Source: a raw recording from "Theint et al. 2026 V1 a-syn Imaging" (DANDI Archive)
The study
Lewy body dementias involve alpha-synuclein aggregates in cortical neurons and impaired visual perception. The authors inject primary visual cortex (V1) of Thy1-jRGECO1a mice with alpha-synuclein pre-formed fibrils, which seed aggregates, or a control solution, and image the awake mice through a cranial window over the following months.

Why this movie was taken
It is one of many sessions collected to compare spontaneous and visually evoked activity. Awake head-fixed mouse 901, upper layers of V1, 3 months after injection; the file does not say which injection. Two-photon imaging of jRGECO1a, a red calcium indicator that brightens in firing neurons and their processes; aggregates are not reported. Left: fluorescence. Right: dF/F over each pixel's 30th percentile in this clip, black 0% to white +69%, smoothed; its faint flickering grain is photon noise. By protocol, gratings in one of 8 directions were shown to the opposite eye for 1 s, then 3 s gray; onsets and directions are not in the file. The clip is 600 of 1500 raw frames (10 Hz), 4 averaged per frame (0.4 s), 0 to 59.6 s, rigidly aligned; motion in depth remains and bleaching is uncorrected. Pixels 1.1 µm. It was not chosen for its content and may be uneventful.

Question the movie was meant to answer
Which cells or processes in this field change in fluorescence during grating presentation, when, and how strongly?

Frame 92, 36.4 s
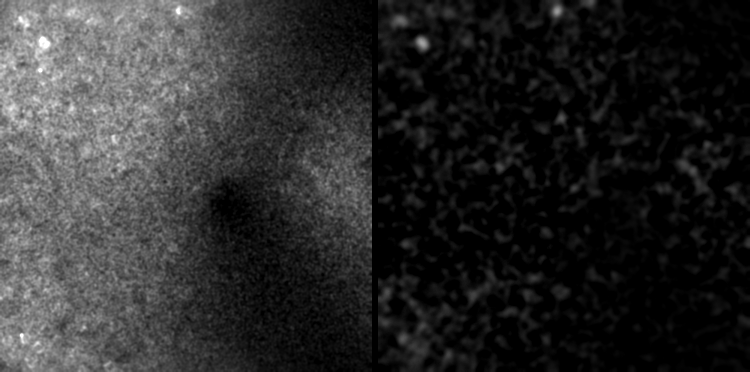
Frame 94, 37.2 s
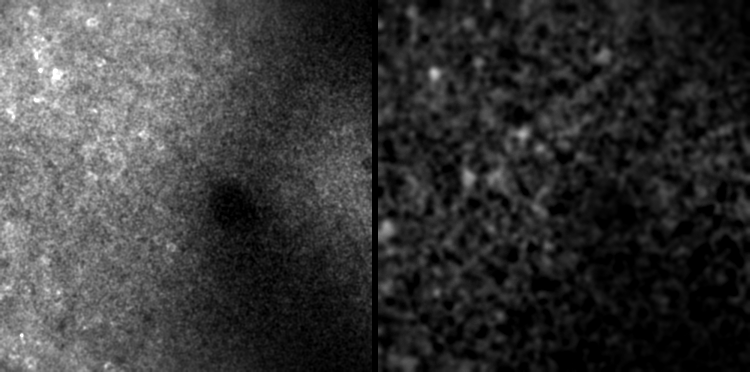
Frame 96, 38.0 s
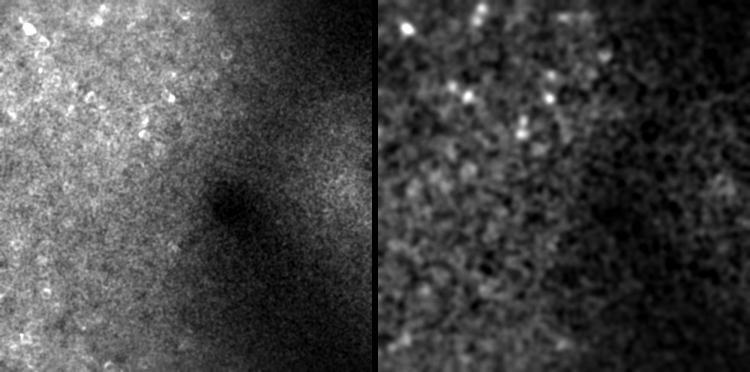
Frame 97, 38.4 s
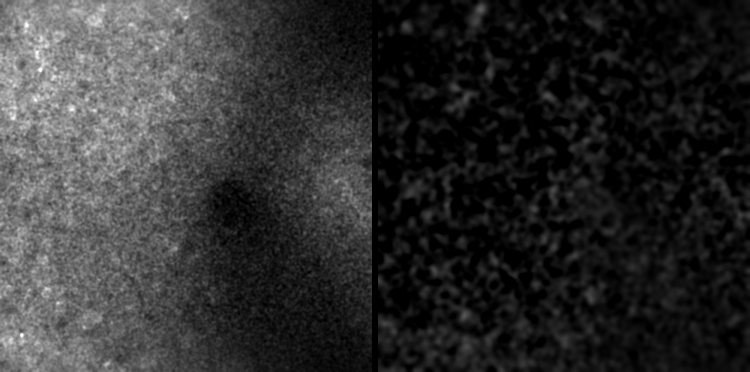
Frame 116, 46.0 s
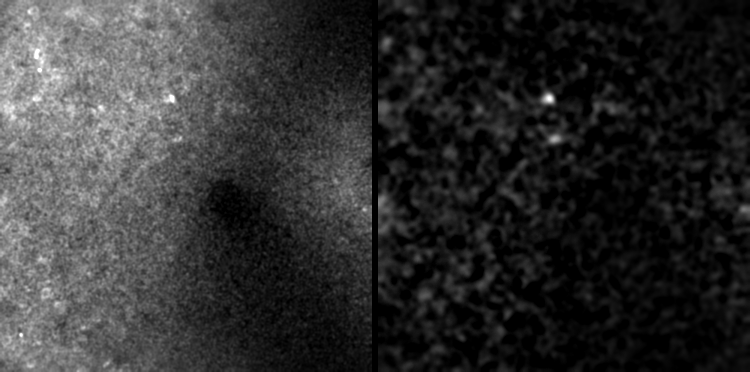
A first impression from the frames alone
Adjacent somata switch on as pairs in the 38.0 s population event. At 38.0 s at least three close pairs of bodies rise together, and all collapse by 38.4 s. The pairs have different orientations and separations: one is oblique, two are roughly vertical. A doubled image from residual motion would give every pair the same offset, so this argues against ghosting. Other pairs appear at 4.8, 47.6, 48.0 and 56.8 s. Local shared input, similarly tuned neighbours or related cells could produce pairing; chance clumping in a dense layer could too.

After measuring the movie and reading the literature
Neighbouring active cells pair up only by chance
In one moment of a mouse visual cortex recording several active nerve cells sat next to another active cell, but such close pairs were no more common than chance over the whole minute or in five other recordings, as far as this test could detect.

The boldest claim kept is a negative one: in six of six movies, close pairs of cells are not active together significantly more often than chance. Three tests could not be run: inspection of native frames, a grating-locked test and draws that include silent cells.

What is seen. At 38.0 s an awake mouse's visual cortex produced a larger-than-usual population event: 17 detected cells within one 0.4 s frame, 13 of them in the bright upper-left of the field. Twelve of the 17 form six pairs closer than 27 px, about 30 µm. The signals are real: members of the four pairs measured rise 61-97%, and the detector finds 763 positive against 2 negative excursions.

Two parts of the description need correcting. One member was already active 0.8 s earlier while its partner was silent, and the four-frame average hides finer timing. Also, two pairs share almost the same offset, which weakens the argument against a doubled image. Doubling remains unlikely, because fixed specks and other bright cells show no copies at that offset and, in three of four pairs, one member fires clearly alone. The fourth pair has only weak solo rises.

What is not supported is preferential recruitment of neighbours. Shuffling activity while preserving each cell's rate and each frame's count gives 22 close pairs observed against 29 expected at 11-18 px, and 40 against 53 at 18-27 px; a finer filter and a test within the upper-left region agree. Frame 96 alone is nominally clustered (p 0.036), but it was chosen by eye, and within its region the pair count is ordinary (5 against 3.9, p 0.34). The six pairs are essentially uncorrelated at other times. Across six movies, 10 of 267 busy frames reach p<0.04, where about 11 are expected.

Results on the other side: frame 90 is more clustered than frame 96 (p 0.002 before correction for 40 frames). Three of five other movies lean above expectation at 11-18 px without significance, and one shows a positive short-range correlation from 13 pairs. Planting 94 artificial partners at 11-18 px was detected, but 54 spread over 11-27 px were missed, so a weak effect could escape. One is known: in mouse V1, tuning similarity declines over about 38 µm (PMC4974656), and cells lie about 15 µm apart horizontally (PMC5078743).

The cause of the event and of its regional concentration is untested. The source preprint could not be opened, and nothing here bears on alpha-synuclein. I conclude that the pairs are most likely chance neighbours in a regionally concentrated event; nothing new remains.

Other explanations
1. Weak local clustering of tuning, neighbours sharing an orientation (about 10%). Known for mouse V1. For: nominal p 0.036 at frame 96; small non-significant excess at 11-18 px in 3 of 5 other movies. Against: not significant within the region, no recurrence, no significant short-range excess in 6 of 6 movies. The proper test, by grating direction, cannot be run because onsets and directions are absent.
2. Regional rather than pairwise activation: 13 of 17 active cells lie in the upper-left region, which holds 106 of 241 ever-active cells. This is part of the best explanation; retinotopy or simply better signal in the brighter field could cause it, untested.
3. Doubling from motion within the 0.4 s average (about 2%). For: two pairs share nearly one offset; one pair lacks strong solo events. Against: no copies of other cells or specks.
4. Two sides of one ring-shaped soma (about 3%, only for the 12-15 px pairs). Against: in the two such pairs examined, one member fires clearly without the other.
5. Clonally related, gap-junction-coupled or pathology-linked cells (<2%). Untested: the movie carries no lineage, coupling or aggregate signal, and the injection is not stated.

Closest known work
Nearest: PMC4974656 (opened in passages): mouse V1 pyramidal tuning similarity decreases with cortical distance, length constant about 38 µm. Same area and calcium-imaging approach; it measures tuning over many stimuli, not pairs in one event. It would predict a weak excess, which we do not detect. Nothing is left as new after it.
PMC5078743 (opened in passages): weak clustering of orientation-selective mouse V1 cells within minicolumns; cells spaced about 15 µm horizontally. That spacing resembles the distances here (12-24 px), so close pairs are anatomically expected.
PMC8643497 (opened in passages): fibril-seeded mice, somatosensory cortex, raised pairwise correlation during whisking but not at rest. Same disease model class; the passages read do not address adjacent pairs.
PMC5519560 (not opened, abstract): V1 neuropil correlations are coherent across the surface; relevant to shared background.

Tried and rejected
Noise: rejected; 763 positive peaks above Z 5 in the clip against 2 negative. Ghosting: judged unlikely by offset, speck and solo-frame checks, with the weak spots listed. Filter choice: a 9 px surround, a 20 px surround and a finer filter agree in main. Region: the remainder of the field gives 49/38.2 at 27-40 px (p 0.060), a non-significant excess at longer range. A check also showed an excess at 120-200 px in other2 (p 0.013), one of 54 comparisons.
Trace correlation against distance: five movies show no positive correlation below 30 px (-0.05 to 0.00), but non-cell points are slightly negative too in four of them, so part is filter-made. Movie other5 goes the other way, 0.113±0.050 at 11-15 px from 13 pairs (non-cell 0.048±0.041): not interpretable. Deficits of close pairs are not claimed as biology for the same reason.
Excerpting and processing: averaging four raw frames (0.4 s) can turn sequential firing into apparent simultaneity and could blur motion; it does not by itself create a preference for neighbours. The single optical plane hides cells above and below. The frame was chosen by eye from 150, which alone can produce a nominal p of 0.036. Not run because data are missing: native-frame check, grating-locked test, silent-cell draws.

